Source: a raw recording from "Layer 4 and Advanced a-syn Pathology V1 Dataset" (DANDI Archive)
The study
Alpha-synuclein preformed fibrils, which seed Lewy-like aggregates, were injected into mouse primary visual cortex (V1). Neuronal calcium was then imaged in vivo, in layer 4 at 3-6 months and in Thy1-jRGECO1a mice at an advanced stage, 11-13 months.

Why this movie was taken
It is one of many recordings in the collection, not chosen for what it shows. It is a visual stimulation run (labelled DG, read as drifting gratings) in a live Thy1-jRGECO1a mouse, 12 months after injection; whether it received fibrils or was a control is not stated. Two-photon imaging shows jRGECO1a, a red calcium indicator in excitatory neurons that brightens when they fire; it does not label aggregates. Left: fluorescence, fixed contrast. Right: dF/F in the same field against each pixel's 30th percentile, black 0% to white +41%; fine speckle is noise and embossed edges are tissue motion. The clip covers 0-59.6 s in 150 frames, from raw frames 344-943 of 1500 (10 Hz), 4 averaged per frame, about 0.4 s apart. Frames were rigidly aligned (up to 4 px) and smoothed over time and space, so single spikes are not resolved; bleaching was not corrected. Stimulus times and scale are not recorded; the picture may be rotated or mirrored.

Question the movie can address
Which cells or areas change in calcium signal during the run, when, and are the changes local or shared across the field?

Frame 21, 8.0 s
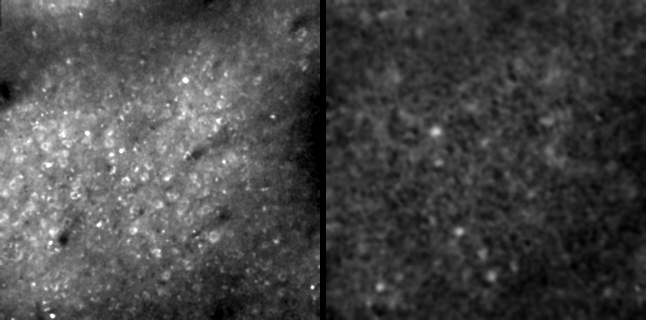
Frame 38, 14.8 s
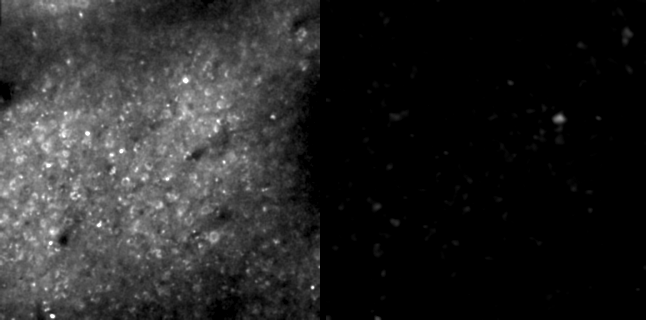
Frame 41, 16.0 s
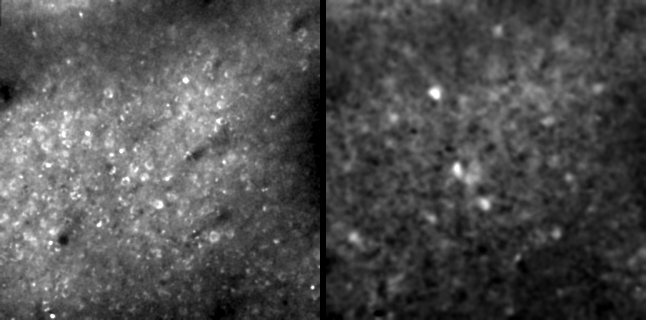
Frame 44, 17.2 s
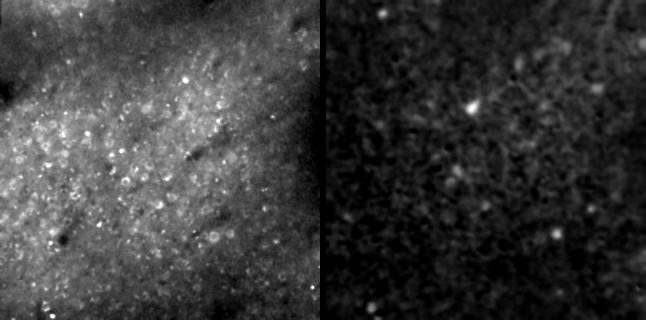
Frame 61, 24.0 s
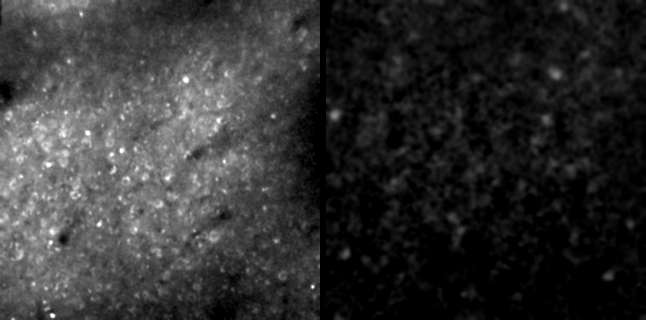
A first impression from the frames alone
One neuron returns on shared crests, with three bouts about 16.4 s apart. Seen: a soma at the same place, by eye, is bright at 8.0-8.4, 11.6 and 24.4 s and weaker at 40.8 s, with at most a faint patch at 57.2 s. The appearances at 8.0, 24.4 and 40.8 s are 16.4 s apart, and all the clear ones fall on or within about a second of a shared crest. Established: V1 excitatory neurons are often tuned to grating orientation and direction, so a tuned cell can fire on selected presentations in a sequence. Inference: this is a candidate for a stimulus-selective cell that the overall lack of 4 s locking among somata would hide. With many cells and few events, chance alignment is quite possible, and the 11.6 s bout does not fit a strict 16 s repeat.

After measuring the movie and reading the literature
One visual neuron, three strong flashes sixteen seconds apart
In a mouse probably viewing moving stripes, one nerve cell lit up strongly four times in a minute, three of them about 16 seconds apart, as an ordinary stripe-preferring cell might, but a rhythm this good can appear by chance among the 250 spots measured.

What is missing comes first. No stimulus log or direction list exists in the record, the other 900 raw frames are not available, and the 16 s repeat does not survive correction for the 250 spots measured: shuffled slot orders give one as good in 30% of runs. Tuning is therefore untested.

What is seen is real activity in one cell. A soma above the middle of the field rises 26-32% after full neuropil subtraction at 8.0, 11.6, 24.8 and 40.4 s, with small bumps near 3.2 and 56.8 s, whatever ring is used. Three of the four strong events, and one of the two weak ones, are about 16.3 s apart. The 40 s bout is as strong as the others.

The recording has a 4 s rhythm. It passes a shuffle test in the field mean of five of six movies, failing in rec_16238617 and tiny in rec_16238641, and is clear in the cell traces of four of six. The grating cycle is the natural source, but this is inferred. Plain additive screen light is unlikely, because the amplitude grows with tissue brightness; a shared gain change is not fully excluded.

The cell's four strong events align with the field period (p = 0.02), but only p = 0.08 if the period may vary. Within the cell a four-slot cycle is better than chance (p = 0.0008). If eight directions ran in order, an orientation-preferring cell would return every 16 s and the 11.6 s event could be the neighbouring orientation. Against this, the population shows no four-slot cycle here, is more similar to itself at 20, 24 and 32 s than at 16 s, and shares the cell's slots only weakly. Pooled event times of all spots barely follow the clock (R 0.07-0.09). Two or three other movies lean towards a four-slot cycle, unproven. The population test would miss a small tuned minority.

Processing: averaging four raw frames, smoothing over neighbouring frames and rigid alignment broaden events to about 1 s, and the excerpt limits the series to four opportunities. These could not create the soma's 26-32% rises or a 16 s spacing, but the short excerpt makes a chance series easy to find. The right panel's 30th-percentile baseline was not used for the trace.

My reading is an ordinary, probably stimulus-driven V1 neuron, its 16 s repeat unproven. Tuned responses in Thy1-jRGECO1a V1 cells are published (PMC6181368). Nothing here bears on alpha-synuclein, since treatment is unknown.

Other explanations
1. Chance 16 s spacing in a sparse cell (about 0.5 for the spacing; compatible with the best explanation). For: best of 250 for four slots, but slot shuffling gives one as good in 30% of runs. Against: p = 0.0008 within the cell.
2. A fixed stimulus order repeating every four slots (about 0.2). For: eight directions in order would make an orientation cell fire every 16 s. Against: no four-slot excess in main (p ~0.33); population similarity higher at lags of 20, 24 and 32 s than 16 s; slot similarity not consistent between movies. The test is weak: a cycle injected in 10% of cells gave z 2.2, in 20% 1.9.
3. Arousal, attention or running unrelated to the stimulus (about 0.25). For: the cell follows the field mean and its clock fit weakens with a free period. Against: phase alignment.
4. Screen light or laser modulation as the source of the 4 s field rhythm (about 0.1). Against additive light: amplitude grows with tissue brightness (main 3.3 to 8.4 units from darkest to bright pixels) and ring-subtracted somata keep it. A shared gain change is not fully excluded, as fractional amplitude is similar in dark and bright pixels. It would not make the soma's events.
5. Neuropil leakage, motion, focus or display scaling for the soma (below 0.05): peaks survive ring subtraction, position stable, silent at the 16 s crest.
6. A fibril-related rhythm (below 0.02): no treatment label.

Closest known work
Nearest, opened: PMC6181368. Thy1-jRGECO1a mice shown gratings in eight directions; subsets of V1 cells gave tuned responses, single trials plotted. Same: indicator, promoter, area, kind of response. Differs: known stimulus times, repeated trials, no fibrils, anaesthetised. Left as new: only this cell's event times in an unlabelled mouse, which is not a new finding.
PMC8643497 (opened, passages): cortical calcium imaging nine months after striatal fibril seeding. Differs: somatosensory cortex, GCaMP6s; no grating tuning in the passages read.
PMC7092962 (not opened; abstract opening): about half of mouse V1 neurons respond to oriented gratings.
PMC8397766 (not opened; abstract opening): V1 grating responses stable across sessions.

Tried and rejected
Neuropil leakage and different somata: rejected. Event triplets at 16.0-16.4 s across cells: 2, against 0.4-0.9 expected, 97.5% limit about 2: no excess. Shared four-slot cycle: absent in main; rec_16238614 p ~0.02 and rec_16238540 0 of 60 shuffles, and four-slot variance is 1.12-1.18 times expectation in three other movies. These favour a four-slot cycle elsewhere, but slot shuffling ignores filtering-induced autocorrelation, the lag-4 slot correlation is not singled out, and many movies and cycles were tried, so it stays unproven. Same stimulus order in all runs: agreement from -0.34 to 0.49, not shown. Slot phase and the 4.05 s step were chosen from the same clip. The first reader's 'lack of 4 s locking among somata': contradicted by power and lag combs, though event times lock only weakly.

